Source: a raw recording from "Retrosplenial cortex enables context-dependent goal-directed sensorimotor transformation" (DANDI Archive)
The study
Thirsty head-fixed mice learn to lick for water within 1 s of a 3 ms single-whisker deflection, but only while one of two background noises plays (alternating every 20 trials); licking after a tone is always rewarded. The authors ask how context changes the flow of cortical activity from sensation to movement.

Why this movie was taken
It is one excerpt of many sessions, not chosen for its content. It shows awake mouse RD039, left dorsal cortex through the cleared skull, widefield; single cells are not resolved. GCaMP6f in layer 2/3 excitatory neurons (line inferred): brighter means more population calcium, though blood volume also alters brightness. One grey dF/F panel, each pixel's 25th percentile subtracted, -2.1% (black) to +3.7% (white); no haemodynamic, motion or bleaching correction was added. Anterior right, lateral up, midline at bottom; the top right corner is outside the brain. 200 frames, 0.15 s apart (15 raw frames averaged), 0-29.85 s; 27.8 µm pixels. Brown noise (whisker not rewarded). Whisker deflections: 2.9 s (first lick ~3.3 s), 9.6 s (~10.0 s), 19.8 s (no lick response); no water. No-stimulus trial: 29.1 s, no lick response. Other movements are not listed.

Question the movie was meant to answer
Does cortical brightness change around whisker deflections and licks in this context, and if so where and when?

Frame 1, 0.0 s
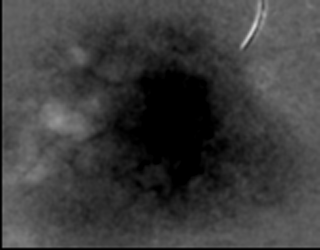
The dorsal cortex of this awake mouse begins with its central sensorimotor territory strongly dimmed, by low layer 2/3 calcium, by extra blood absorbing light, or by both, while patches of posterior cortex are more active. The dF/F signal is at or below the bottom of the scale in the middle of the hemisphere, probably orofacial and limb sensorimotor cortex, and the jagged medial margin of this territory hints at surface vessels. Separate brighter patches stand out toward the back, probably in visual or adjoining association areas. No whisker stimulus has been given, so this pattern reflects ongoing activity, which in awake mice varies with arousal and movement. The dark centre is relative to each pixel's own baseline and does not mean silent neurons.

GCaMP6f brightens when spiking and synaptic input raise calcium in layer 2/3 excitatory neurons, and each pixel pools many cells and their processes. From other work, a whisker deflection reaches the barrel cortex through brainstem and thalamus within tens of milliseconds, evokes focal responses in primary and secondary whisker somatosensory cortex, then excites whisker motor cortex (PMC8285666); licking recruits frontal and orofacial motor areas. Brown noise means that whisker licks earn nothing. The coming deflections therefore test whether sensory input still evokes a cortical response, and whether activity differs when the mouse licks anyway.

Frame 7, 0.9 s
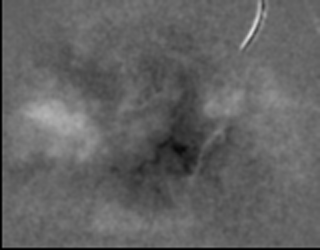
The central sensorimotor cortex climbs out of its low state within a second, with no stimulus given, so this is a spontaneous shift. The dark territory shrinks inward from its edges, slowly until 0.3 s and faster from 0.5 s, leaving only a medial remnant by 0.9 s. Meanwhile the posterior patch, probably visual or association cortex, strengthens and widens, and a compact patch appears just anterior to the recovering centre, probably at the border of orofacial somatosensory and motor cortex. The posterior patch was already active, so this is not a simple wave from one source.

Blood probably contributes to the recovery. The last dark remnant branches like surface vessels, so falling blood volume after an earlier dilation could unmask fluorescence as neuronal calcium also returns. A thin vessel beside it stands out brighter, through narrower calibre or a slight tissue shift. The focal patches fit local population activity better, though movement or arousal could drive both components. The first deflection will therefore arrive on a shifting baseline.

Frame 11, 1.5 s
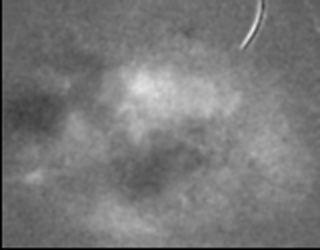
Activity moves from posterior cortex to the lateral part of the central territory, still without a stimulus. A patch here, probably whisker somatosensory cortex, appears faintly at 1.1 s, strengthens through 1.4 s, and by 1.5 s extends anteriorly as a broad band toward orofacial somatosensory cortex, where the compact anterior patch had been. Such a rapid, regional rise fits synchronized layer 2/3 firing better than blood washout alone. Self-generated movement with sensory feedback could drive it, but no movement record is available here.

Meanwhile the posterior patch fades and fragments, its remaining activity lying more medially, and part of its former site drops low. Declining calcium probably explains this, perhaps with a delayed blood-volume increase. Near the midline, probably retrosplenial cortex brightens from 1.2 s. The medial remnant stays low but shallower, its vessel-like branches fading, which supports a recovering blood component.

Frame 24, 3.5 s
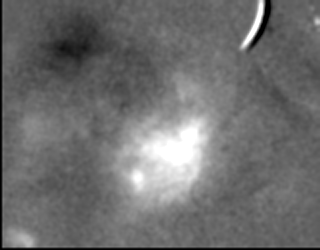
Medial sensorimotor cortex, probably the limb areas, becomes strongly active after the deflection at 2.9 s, as the mouse starts to move. The medial territory jumps by about 1.5% dF/F at 3.2 s and saturates the scale by 3.3 to 3.5 s, spanning the first lick at about 3.3 s. The field's edge contrast jumps with it, suggesting body movement just before that lick. The broad, region-shaped rise fits motor output and sensory feedback better than image shift alone, while frontal cortex stays comparatively dim.

A barrel response is hard to isolate. Primary and secondary whisker somatosensory cortex rise only 0.4 to 0.5% in the frame after the deflection, far less than the spontaneous flare there at 2.1 s. The stronger rise by 3.0 s lies farther anterior, around orofacial somatosensory cortex, and may reflect preparation of jaw and tongue or continued spontaneous activity. Activity then moves medially as this patch fades. Posterolateral cortex, near the auditory area, drops low by 3.5 s, possibly through suppressed firing; in other work locomotion reduces sound-evoked responses there (PMC10499203). The abrupt posterior midline spot may partly be motion near a vessel.

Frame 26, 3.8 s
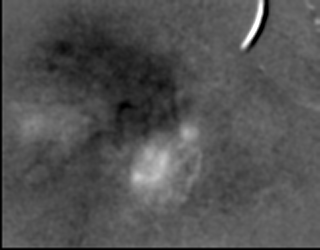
The movement-related activity in medial sensorimotor cortex subsides soon after the first lick, falling about 1% dF/F per frame between 3.5 and 3.8 s. Less synchronized firing, followed by rapid calcium clearance and GCaMP6f's fast decay, probably explains this. By 3.8 s a posteromedial patch and a compact anterolateral spot stay active, perhaps separate limb representations. Because the loss is uneven, these subregions probably disengage at different times; further licks or limb movements could sustain them, but cannot be verified here.

The low state spreads from posterolateral cortex into lateral somatosensory territory, reaching the edge of the active patch by 3.8 s. A dark, hooked, vessel-like feature sharpens within it, so arteriolar dilation after the activity at 2.1 to 2.9 s now probably adds to reduced firing, giving blood a larger role than I allowed at 3.5 s. The posterior midline spot vanishes while strong edge contrast persists, so sustained displacement alone does not explain it.

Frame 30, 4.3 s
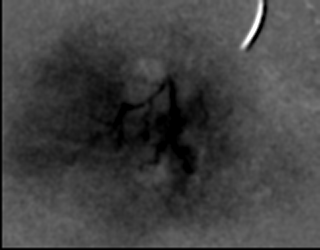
The cortex moves from movement-related calcium activity into a blood-volume response, as the surface arterioles supplying sensorimotor cortex probably dilate. A branching tree sharpens laterally by 3.9 s, thickens along its trunk by 4.1 s, and extends into the medial limb territory by 4.3 s. This follows the earlier lateral-to-medial order of activity and comes about 1 s after the medial peak, as expected when active neurons and astrocytes relax arteriolar smooth muscle; fading calcium may also have unmasked the medial branches. The added haemoglobin absorbs light, so the broad low state no longer measures neuronal silence.

The posteromedial patch fades steadily and the anterolateral spot disappears, probably through falling calcium plus absorption, since a dark branch now crosses the patch. The posterior patch drops abruptly between 3.9 and 4.1 s, more suggestive of falling calcium. Lateral somatosensory cortex instead brightens locally by 4.3 s without a new deflection, possibly renewed spontaneous or movement-related firing. The similarly dark centre at 0.0 s, over the same fork, was probably partly vascular too.

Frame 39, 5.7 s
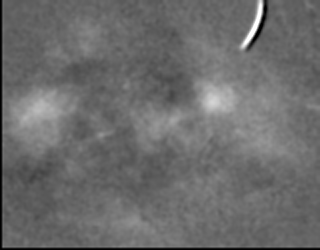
Lateral somatosensory cortex fires a spontaneous burst while the blood-volume response is still strong. The patch that began at 4.3 s strengthens by 4.5 s, spreads anteriorly across the vessel fork by 4.8 s and is largely gone by 5.1 s. So quick a rise and fall, with no stimulus, fits population calcium. Activity then favours frontal, probably anterolateral and orofacial motor, cortex: a weak patch at 4.8 s grows into a band by 5.3 s.

The arterioles meanwhile probably return toward resting calibre. The lateral trunk lightens by 4.8 s while medial branches stay dark, but it darkens again at 5.1 s as the local flare fades, so bright tissue had partly masked it and the order of recovery is unclear. The tree has faded by 5.7 s, roughly 1.3 s after its peak.

The centre fills in fastest after 5.4 s, probably from returning calcium plus blood washout. Posterior cortex and a compact patch at the orofacial sensory-motor border are now brightest, resembling 0.9 s. This suggests a recurring network state, perhaps set by arousal or movement, rather than a whisker-specific response.

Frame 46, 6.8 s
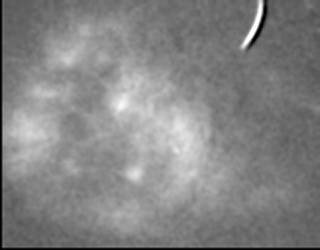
Somatosensory and neighbouring motor cortex enter a broad spontaneous active state, with no stimulus given since 2.9 s. The compact anterior patch is gone by 6.0 s while activity builds just medial and posterior to it. By 6.3 s an oblique band runs from lateral, probably barrel, cortex toward the anteromedial limb and motor territory. As after 0.9 s, a posterior-plus-anterior pattern gives way to central activity, which supports a recurring network sequence.

This time posterior cortex goes quiet as the band peaks, then reactivates in separate patches by 6.5 s, probably visual and association areas. Such a quick loss and return fits population firing, not blood. Small hotspots also appear at successive, more posterolateral sites, suggesting local groups synchronizing in turn rather than one steady wave.

By 6.8 s posterior and central regions are active together while frontal cortex stays dim, perhaps reflecting arousal or unrecorded movement. The dark vascular tree has not returned; residual washout may add a slower brightening.

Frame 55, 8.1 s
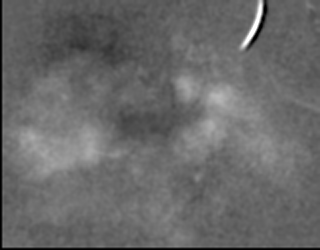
The spontaneous active state moves forward and then breaks up, still with no stimulus. Between 6.9 and 7.2 s the broad central activity gives way to an arc from lateral somatosensory cortex into anterolateral and frontal territory, probably orofacial sensory and motor cortex. Its strongest part becomes a wedge by 7.5 s, then splits into separate patches by 8.1 s, as if synchronized firing now persists only in local groups.

Posterior areas take turns too. A posterolateral patch, perhaps auditory or lateral visual cortex, peaks around 7.4 s, while posteromedial cortex, probably retrosplenial, dips sharply at 7.2 s and stays lower until about 7.8 s. A dip lasting about half a second fits a pause in firing better than blood. Visual or association cortex then flares and shifts medially.

The centre darkens from 7.7 s and the posterolateral site by 8.1 s, each roughly 1 s after its own peak. Falling calcium, possibly with some added blood, could explain this, since no clear branching tree has returned.

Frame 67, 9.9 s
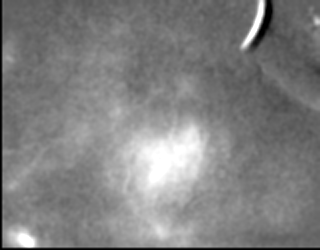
The second whisker deflection, at 9.6 s, is followed by another strong activation of medial sensorimotor cortex, which saturates the scale by 9.9 s, at or just before the first lick (~10.0 s). The lateral patch fades as the medial one rises. The posterior midline spot returns by 9.8 s and edge contrast strengthens, as in the first trial, so the body probably moves within 0.3 s of the deflection. This repeat supports preparation for movement, body movement or its sensory feedback, with motion probably adding to the midline spot.

A whisker response is possible but small. The compact patch at 9.6 s lies nearer orofacial than barrel cortex and fades by 9.8 s, when primary and secondary whisker somatosensory cortex rise by about 1% dF/F. Barrel cortex had nevertheless reached a higher level at 9.2 to 9.3 s without a stimulus, following a saturating flare beside orofacial cortex at 9.0 s, and movement may contribute to the later rise. Frontal cortex is low at 8.7 and 9.3 s but partly recovers between, too fast for blood alone and probably reflecting alternating network firing. The dark centre of 8.1 s is gone by 8.4 s.

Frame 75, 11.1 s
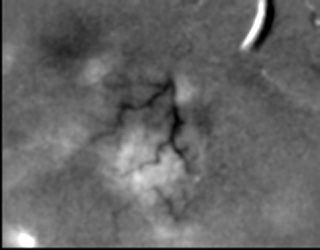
The movement-related activity in medial sensorimotor cortex peaks around and just after the first lick, then declines as its arterioles probably dilate. The saturated core grows by 10.1 s, dips at 10.2 s and is largest again at 10.4 s, when it extends posteromedially; its anterior part dims by 10.5 s. Neighbouring limb territories probably engage in sequence, consistent with continuing movement or sensory feedback, and the posterior midline spot also persists to 11.1 s. The fall by 10.7 s comes while the vessels are barely visible, so falling calcium probably starts the decline.

The vascular tree seen after the first trial then returns, faint laterally at 10.7 s, crossing the active patch by 10.9 s and dark throughout by 11.1 s. Its branches darken against tissue that is still active, favouring added haemoglobin over mere unmasking by fading calcium.

Lateral somatosensory and posterolateral cortex, the latter near the auditory area as in the first trial, become low by 10.5 s, before the tree is prominent, perhaps through reduced firing, though capillary blood could contribute. Lateral cortex, including probable barrel cortex, shows no strong late response to the deflection.

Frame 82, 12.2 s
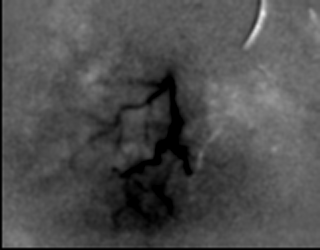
The arterioles supplying sensorimotor cortex go into a much larger dilation while a second, smaller burst of medial activity plays out. Between 11.1 and 11.6 s calcium rises again locally in the medial limb territory, strongest where the arterial trunk forks, probably from continuing movement or its feedback. That focus fades by 11.7 s, and a patch just posterior to it persists until about 12.0 s. The posterior midline spot and edge contrast weaken from 11.3 s, consistent with movement subsiding.

The vascular tree darkens and widens in sequence: lateral trunk by 11.3 s, then the fork and the medial branches together by 11.7 to 11.9 s. In other work dilation spreads between vessel segments by endothelial conduction, though local activity timing could also set this order, and bright active tissue may delay the apparent medial darkening. The diffuse darkening between medial branches probably combines capillary blood with falling calcium. The response is still strong 2 s after the first lick.

Frontal, probably motor, cortex meanwhile brightens modestly from 12.0 s, outside the dilated territory.

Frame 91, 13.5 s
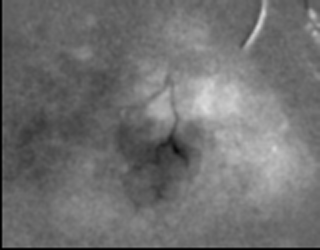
The arterioles finish their dilation and return toward resting calibre, while calcium activity restarts around them without a stimulus. The fork is darkest and widest at 12.3 to 12.6 s, roughly 1 s after the second medial burst, so that burst probably prolonged the response. The lateral trunk then thins by 12.9 s and is faint by 13.5 s, while the fork stays dark longest, so here recovery runs from lateral to medial.

Cortex just anterior to the trunk, probably at the orofacial somatosensory-motor border, fires in a compact patch at 12.9 s, weakens at 13.1 s and returns more broadly by 13.5 s, joined by frontal cortex. Such a rapid reversal fits calcium. Medial limb cortex remains a rounded low domain, through lingering capillary blood, reduced firing, or both.

A thin bright vessel, on the course seen at 0.9 s, stands out at peak dilation and fades as arterioles recover. Altered oxygenation, a change of calibre or a slight tissue shift could each explain it.

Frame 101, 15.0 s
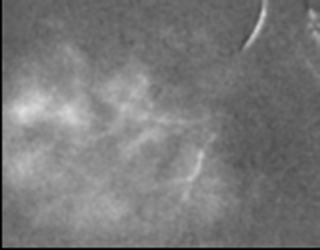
The arterioles complete their recovery as spontaneous activity shifts from front to back, with no stimulus given. Anterior cortex first fires strongly, nearly saturating at 13.7 s over the orofacial sensory-motor border, with a second focus toward anterolateral motor cortex. The rounded medial low domain fills in quickly by 13.8 s and the dark fork is gone by 14.6 to 14.7 s, probably through blood washout and returning calcium together.

Anterior activity narrows to one compact patch at 14.0 s, then falls quiet while a posterolateral patch flares at 14.3 s, perhaps auditory or lateral visual cortex. Cortex around the lateral trunk, anterior to the probable barrel area, drops low at that moment and brightens by 14.6 s; so brief a dip fits paused firing, perhaps with residual blood along the trunk. By 15.0 s separate posterior patches dominate and frontal cortex is low, without the anterior partner seen at 0.9 and 5.7 s.

An anteromedial vessel, partly dark at 14.0 s, is bright by 15.0 s. It may have narrowed, or small tissue shifts may have altered its edges.

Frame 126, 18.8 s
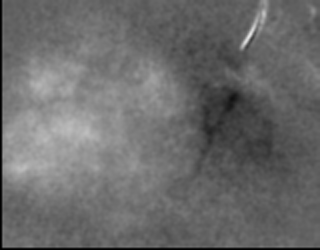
Spontaneous activity in this cortex swings through another cycle, ending in a probable arteriolar dilation over frontal cortex, with no stimulus given. Posterior and central areas are broadly active at 15.6 s, but by 16.2 s the centre and medial strip, probably including retrosplenial cortex, are low; so quick a loss fits falling calcium, perhaps with added blood. Posterior and anterior patches then remain at 16.8 s, the recurring pattern seen at 0.9 and 5.7 s. Anterior, probably orofacial and frontal motor, cortex fires strongly as a wedge from 17.3 to 18.1 s. Posterior cortex is low at 17.6 s, but by 18.1 s most of the hemisphere has joined, and at 18.5 s posterior cortex flares to saturation as the wedge falls.

By 18.8 s the wedge's territory is dark and crossed by a darker vessel, about 0.7 s after its last strong activity, while posterior cortex stays active. Dilation, with falling calcium, thus seems to follow local activity without a recorded lick. A vessel on nearly the same course was bright at 15.6 and 17.6 s, which could mean an arteriole changing calibre, though bright and dark edges side by side point to slight tissue shifts as well.

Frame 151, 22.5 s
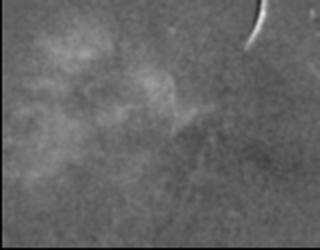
The third deflection, at 19.8 s, finds lateral somatosensory cortex active but does not bring the strong medial sensorimotor activation seen in both lick trials. A compact patch between the barrel and orofacial areas is already present at 19.4 s and is larger and brighter by 20.0 to 20.1 s. Primary and secondary whisker somatosensory cortex rise by 0.8 and 0.7% dF/F in the frame after the deflection, without signs of movement, as a small whisker response should. The same region fires again at 21.3 to 21.9 s without a stimulus, so one trial cannot separate evoked from spontaneous activity.

Medial limb cortex stays dim at 20.0 and 20.7 s, and only a weak low area follows, not the dark arterial tree. With no lick, this supports linking the medial activity and its large dilation to movement rather than to the whisker input.

Posterior cortex flares from 20.3 s, peaks at 21.0 s, probably in visual or association areas, then fragments. Frontal cortex recovers from its dark state by 20.0 s, brightens anterolaterally at 20.4 to 20.7 s and dims again by 21.9 s. The arterial trunk and hook, no longer dark, stand out as bright lines by 22.1 s. By 22.5 s activity has weakened nearly everywhere.

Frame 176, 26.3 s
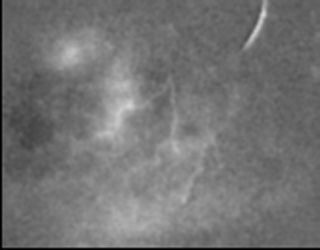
Posterior and somatosensory cortex take turns firing, with no new deflection. A posterior patch, probably visual or association cortex, flares from 23.1 s. By 23.7 s lateral somatosensory cortex is strongest, and it stays active at 24.3 s while posterior cortex drops low. Posterior cortex reactivates at 25.1 s, beside a lasting posterolateral patch near the auditory area, and falls again by 25.6 s, too quickly for blood alone. By 26.3 s somatosensory activity has shifted posteriorly into probable barrel cortex with no deflection, and medial cortex, probably retrosplenial, brightens; frontal cortex stays dim.

The arterioles meanwhile probably carry less blood. The trunk and hook that were dark after both lick trials stay bright throughout, with medial branches clearer by 26.3 s. Less haemoglobin above the tissue would unmask fluorescence. Because each pixel's baseline is its lower quartile, which on the trunk falls near the edge of the dilated episodes, a slow return to resting calibre could explain this as well as true constriction, and small shifts could sharpen edges. In other work, even brief whisker and body movements dilate cortical arteries (PMC8802326); reduced movement here is a guess.

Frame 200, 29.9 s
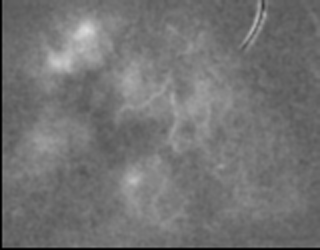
Posterior and somatosensory cortex, then anterior cortex, fire in one of the strongest spontaneous bursts of the movie, with no stimulus given. An intense band from posterior cortex into probable barrel cortex peaks at 26.7 to 26.9 s; an anterior arc, probably orofacial and frontal motor cortex, follows at 27.2 s, and both have largely collapsed by 27.4 s. At 27.8 s a compact lateral somatosensory patch then flares to saturation, as large as the medial activation of the lick trials, and is gone by 28.1 s. So brief and strong an event fits synchronized local firing. The arc's territory is low from 27.6 to 28.4 s and mostly recovered by 28.7 s, through reduced firing, blood, or both, since no clear dark vessel crosses it.

The arterial tree stays bright after both events and brightens further at 29.3 s before fading, although the flare lay beside its trunk. Strong but brief local calcium activity therefore does not by itself bring the large dilation seen after licking within 2 s.

The no-stimulus trial at 29.1 s brings no strong medial activation, only a small posteromedial hotspot at 29.6 to 29.7 s; posterolateral patches dominate by 29.9 s. Within this excerpt, strong medial activation plus large dilation accompanied only the two lick trials, while any whisker response was small beside ongoing activity.

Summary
Layer 2/3 excitatory neurons in this dorsal cortex fire in regional bursts that rise and fade within about a second, while surface arterioles probably change calibre more slowly and alter the same signal. The movie opens with a broad low state, probably partly vascular, which recovers by about 1 s. Spontaneous activity then moves among posterior, whisker and orofacial somatosensory, and frontal cortex. After the deflections at 2.9 and 9.6 s, medial sensorimotor cortex, probably limb areas, saturates the scale by 3.3-3.5 and 9.9-10.5 s, around the first licks. As this activity falls, a dark arterial tree appears, strongest near 4.3 and 12.3-12.6 s, then clears by 5.7 and 14.7 s; a second local medial burst at 11.1-11.6 s probably prolonged the later response. Spontaneous activity continues, including a saturating posterior flare at 18.5 s, a posterior-to-anterior burst at 26.7-27.2 s and a saturating lateral somatosensory flare at 27.8 s. The deflection at 19.8 s, without a lick, brings neither medial saturation nor the dark tree. Later the arterioles look bright, through narrowing or a slow return to resting calibre.

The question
The movie answers partly. Brightness clearly changes around the two lick trials: mean medial sensorimotor signal reaches 2.6% dF/F by 3.3-3.5 s and nearly 3% at 10.1-10.4 s, then darkens along arterioles at 3.9-5.4 s and 10.7-13.5 s. In a GFP mouse of the same dataset, licks brought at most a 0.7% medial rise but a similar later darkening, so the rise is probably calcium and the dark tree blood. Frames at 20.0-20.7 s and 29.1-29.9 s show no comparable medial rise without licking. This links the rise to movement, its preparation or feedback, not to licking alone: medial cortex also reached 2.0% spontaneously at 6.8 s. Only two lick trials were seen and body movement is unrecorded. A small whisker response is likely but not shown by any single trial: primary and secondary whisker somatosensory cortex rise by 0.4-1.1% in the frame after all three deflections, steps seen in under 8% of other frames, yet barrel cortex rises by up to 2.0% spontaneously (9.2, 27.8 s). With one context, the movie cannot show a context effect.

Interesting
1. The large arterial darkening follows both lick trials but not the burst at 26.7-27.2 s or the equally saturating lateral flare at 27.8 s, at least within 2 s. Another mouse of the dataset shows medial saturation and then a dark tree with signs of body movement but no listed trial. Dilation may therefore depend on movement, arousal or sustained medial firing more than on licking or brief local calcium. Confidence is moderate for the difference, low for its cause. Haemoglobin-sensitive reflectance imaging with body video and pupil tracking would test this.

2. The dark tree begins laterally and reaches the medial branches about 0.3-0.6 s later (3.9-4.3 and 10.7-11.9 s); the lateral trunk clearly clears first only after the second trial. Dilation could spread along the endothelium or follow the order of neuronal activity, and bright medial tissue may hide its start. Confidence is moderate for the order of onset, low for the mechanism. Two-photon diameter measurements with focal optogenetic stimulation could separate these.

3. Posterior-plus-anterior patterns recur at 0.9, 5.7, 14.1 and 16.8 s, and broader central activity follows within about 1.5 s. The anterior patch lies each time at the orofacial sensory-motor border. This may be a recurring network state. Confidence is low, since other sequences also occur. Sequence statistics against shuffled data, in haemodynamically corrected long recordings with behaviour, would test it.

